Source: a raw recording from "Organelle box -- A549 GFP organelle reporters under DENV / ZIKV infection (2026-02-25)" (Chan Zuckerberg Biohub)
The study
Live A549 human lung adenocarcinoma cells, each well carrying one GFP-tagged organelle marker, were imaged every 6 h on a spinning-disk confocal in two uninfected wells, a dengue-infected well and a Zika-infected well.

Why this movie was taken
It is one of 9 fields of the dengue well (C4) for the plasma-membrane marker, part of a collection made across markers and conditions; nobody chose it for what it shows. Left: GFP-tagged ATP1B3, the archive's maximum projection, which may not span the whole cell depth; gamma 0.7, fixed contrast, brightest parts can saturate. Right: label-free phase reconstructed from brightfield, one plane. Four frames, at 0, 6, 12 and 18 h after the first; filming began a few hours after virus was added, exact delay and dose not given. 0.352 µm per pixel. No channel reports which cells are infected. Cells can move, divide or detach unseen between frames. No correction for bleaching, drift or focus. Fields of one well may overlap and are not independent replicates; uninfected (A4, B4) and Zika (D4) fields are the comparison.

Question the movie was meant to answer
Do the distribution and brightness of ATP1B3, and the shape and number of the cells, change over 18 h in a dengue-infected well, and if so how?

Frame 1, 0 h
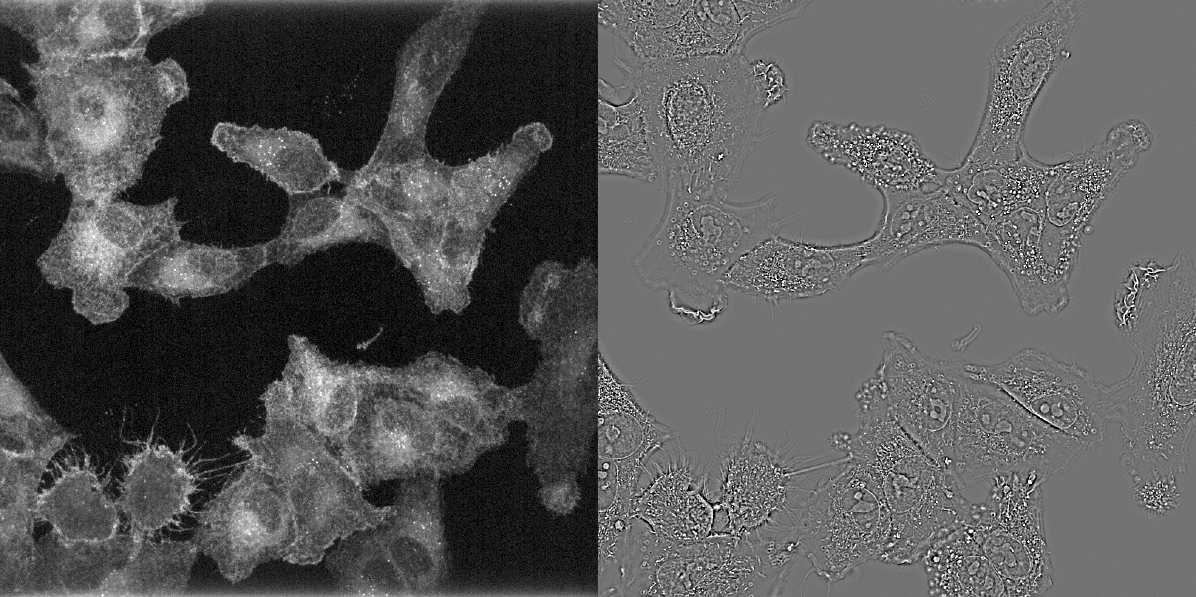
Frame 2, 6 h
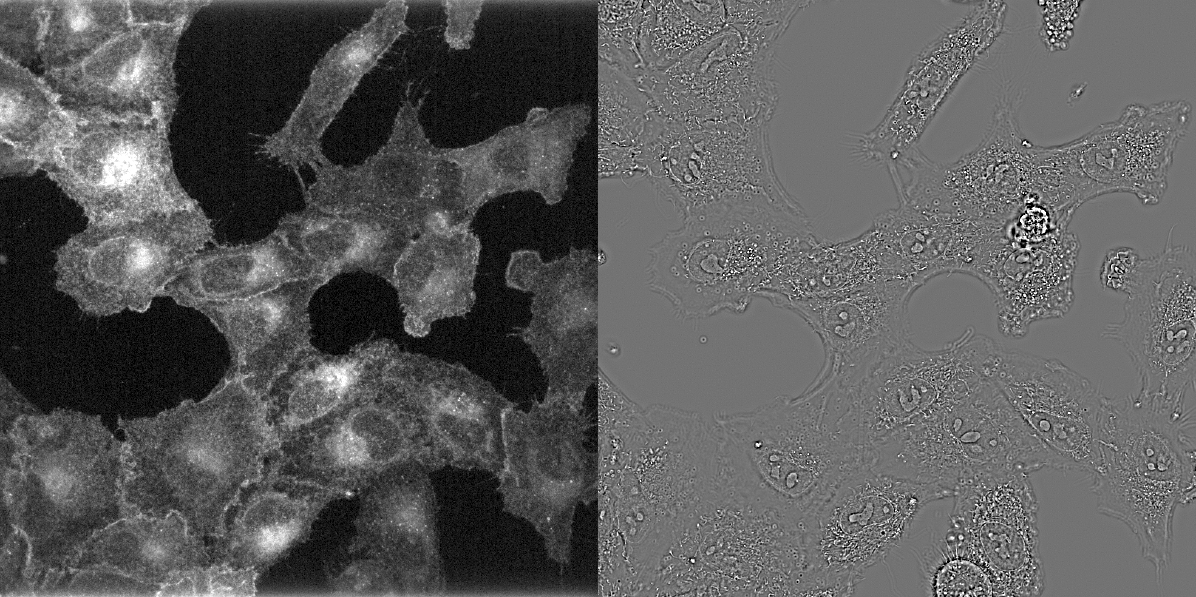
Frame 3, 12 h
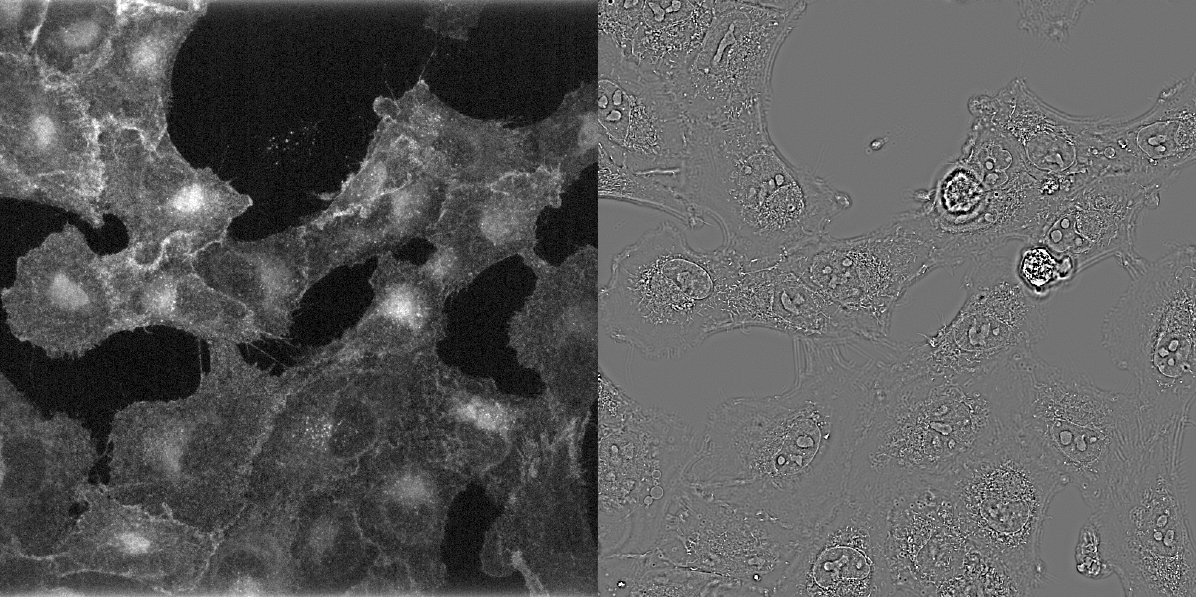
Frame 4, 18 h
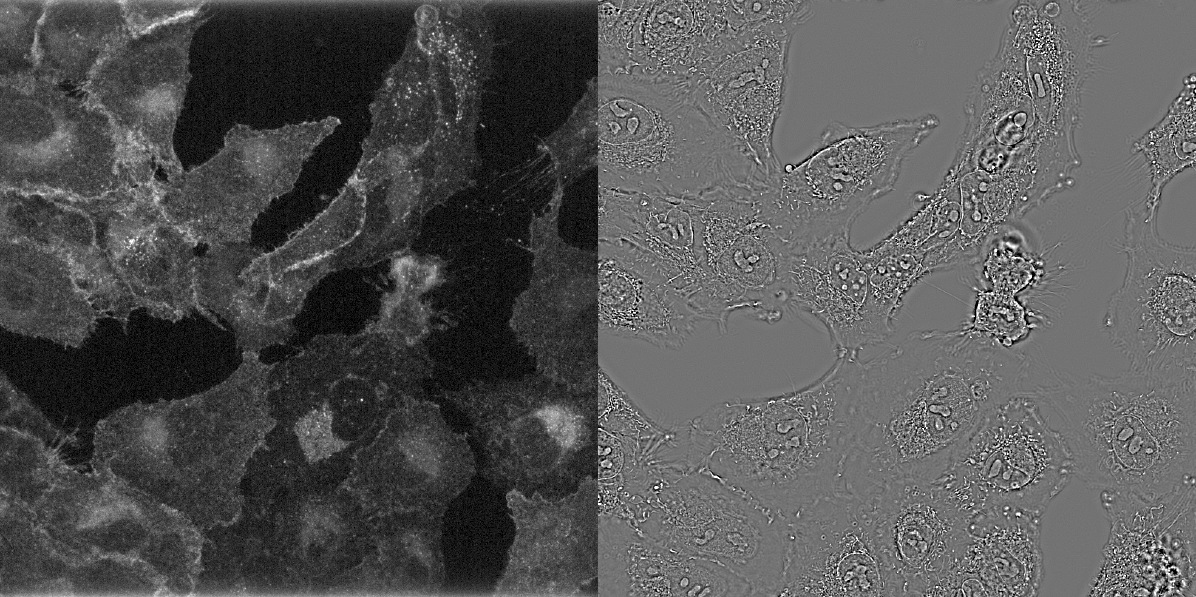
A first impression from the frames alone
A juxtanuclear cluster of ATP1B3 puncta may become a sharp-edged patch in a cell that has lost most other label. Seen: at 18 h one cell has a compact, granular, sharply bounded ATP1B3 patch beside a dark nucleus, while its cytoplasm and edges are very dim. At 12 h a cell with its nucleus in nearly the same place held a loose cluster of discrete puncta on the same side of the nucleus, and its cytoplasm was already dim. The earlier notes treat the patch as present only at 18 h, so this possible precursor is new. Known: flaviviruses remodel ER membranes and can alter Golgi and endosomal traffic. Inference: endosomes or Golgi elements carrying pump may have gathered into one compartment while the surface pool emptied. Alternatives are a retention compartment in the ER, an aggresome-like accumulation, an overlapping lobe of another cell, or a different cell having moved in during the 6 h gap.

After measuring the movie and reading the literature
Sodium-pump label gathers into one sharp-edged patch
In one cell of a dengue-exposed well, followed from 12 to 18 hours by its nucleus, a tagged sodium-pump subunit dims across the cell while loose dots beside the nucleus give way to one sharply bordered patch lying over the cell's crowded organelle zone; whether dengue caused it is untested.

The tests that would decide this cannot be run: no channel shows infection or names the compartment, and no frame lies between 12 and 18 h. One test that could be run went against a viral reading: bright regions lying in phase-granular zones are as common in uninfected fields (7 of 99) as in virus wells (11 of 187).

What is seen concerns one cell. ATP1B3 is a sodium-pump subunit normally spread over the surface, with a soft pool by the nucleus. At 18 h this cell's label forms a 211 µm² angular patch beside the nucleus, with an edge about 1 µm wide and no saturation. Among 286 bright regions in six fields, only this and one Zika mass combine such contrast with such an edge.

The link to 12 h holds. The nucleoli form the same pattern, and a tight nuclear template finds this nucleus at 0.43 against 0.20 elsewhere. At 12 h discrete puncta lay on the same side. Mapping the outline back shows the zone gained 26% summed signal while its surroundings halved, so this is gain as well as unmasking, although a hand-placed comparison shows little gain. Puncta becoming the patch is inferred. The cell was not clearly dimmer than neighbours at 12 h, and its later loss is matched by 32% of boxes in the field.

The exact form appears in none of five other movies. Looser relatives occur in the Zika field and one of two other dengue fields, and in neither uninfected field, but that split depends on a cut chosen after seeing the data; a looser cut finds five in uninfected fields. Zika masses are rounder and smoother. Signal from 12 to 18 h fell in four of four virus fields and none of two uninfected, with one well per virus. Projection might exaggerate surface loss or flatten a thick organelle pile, but hardly creates the new boundary alone.

The nearest work I opened, PMC10754076, shows ER clusters converging into perinuclear replication compartments in Zika and, it states, dengue. New here would be only the cargo. I favour condensed endomembranes holding ATP1B3 (0.45) over an ordinary Golgi or recycling pool (0.33) and lysosomal, aggregate or autofluorescent material (0.17). I found no report of ATP1B3 relocating in flavivirus infection; the record reports no results. The event is real; a dengue cause is untested.

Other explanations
1. Ordinary Golgi/recycling pool, condensed or unmasked as surface label fell (about 0.33). For: soft juxtanuclear masses in all 6 fields; uninfected median plateau/base 1.7-2.2; phase-granular zones equally common in uninfected. Against: 1 µm edge, angular 211 µm² shape, 26% summed gain; 0 of 99 uninfected regions have plateau/base >=2.5 with edge <=4 px.
2. Lysosome/autophagy or aggresome-like store, or autofluorescence of a stressed cell (about 0.17). For: granular texture, earlier puncta; 1 cell in dengue 5 full of bright vesicles already at 0 h. Against: zone nearly filled, nucleus looks healthy. Autofluorescence needs an untagged line.
3. Lobe of another cell (about 0.03). Against: contour follows the nucleus and this cell's organelle zone, no cell edge in phase there.
4. Different cell moved in (about 0.02). Against: a check match, a check nucleoli.
5. Processing. Display scale and gamma cannot make the edge: it survives linearising and no pixel is saturated. Nothing is averaged over time. Maximum projection could omit the upper membrane and exaggerate surface dimming, and could flatten a thick organelle pile into a patch; it cannot by itself make a boundary present at 18 h and absent at 12 h unless focus range changed. Bleaching common to all wells is disfavoured by 0 of 2 uninfected fields fading.

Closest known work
Nearest, opened (passages): PMC10754076, live imaging of an ER marker in HeLa; Zika clusters ER at several sites, and clusters grow, merge and converge in perinuclear main replication compartments from about 16 hpi; dengue stated to do so (its Fig. S2, not seen). Same: scattered clusters preceding one perinuclear mass, similar hours. Differs: ER marker and NS-protein staining; no sodium pump and no surface loss in passages read. Left as new: only the cargo, ATP1B3-GFP, in 1 cell.
PMC9640912 (opened, passages): perinuclear ER reporter signal rises over 20 h in dengue, not in uninfected. Same: perinuclear rise with time. Differs: ER reporter, no surface protein.
PMC7363852 (opened, passages): pump inhibitors block Zika. Differs: no pump localisation in passages read.
PMC8435300, PMC7708840 (abstracts): Zika factories with scarcely visible Golgi; dense central ER matrix. Differ: no pump.
PMC9456234 (abstract): EMC10 sustains ATP1B3 expression; PMC6521869 (abstract): EMC binds NS4B and colocalises with the dengue replication organelle. A possible route, untested.

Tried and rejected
Loose detector also caught junction ridges and vesicle-filled cells; not used as evidence. Refit on >=500 px regions recovers the visible target. Against my reading: an uninfected mass had the highest contrast of all (4.4), though with a soft 6.3 px edge near the image's bright top band; plateau/base >=2 with edge <=4 px gives 5 uninfected detections; the phase-granular match is not virus-specific, 7 of 99 uninfected v 11 of 187; the cell's dimming is matched by 32% of boxes in its field; hand-placed 12 h cluster was nearly as bright as the patch; loose template gave a weak match; template links to 0 and 6 h failed. A check's 12 h regions and a check's boxes are hand-placed.

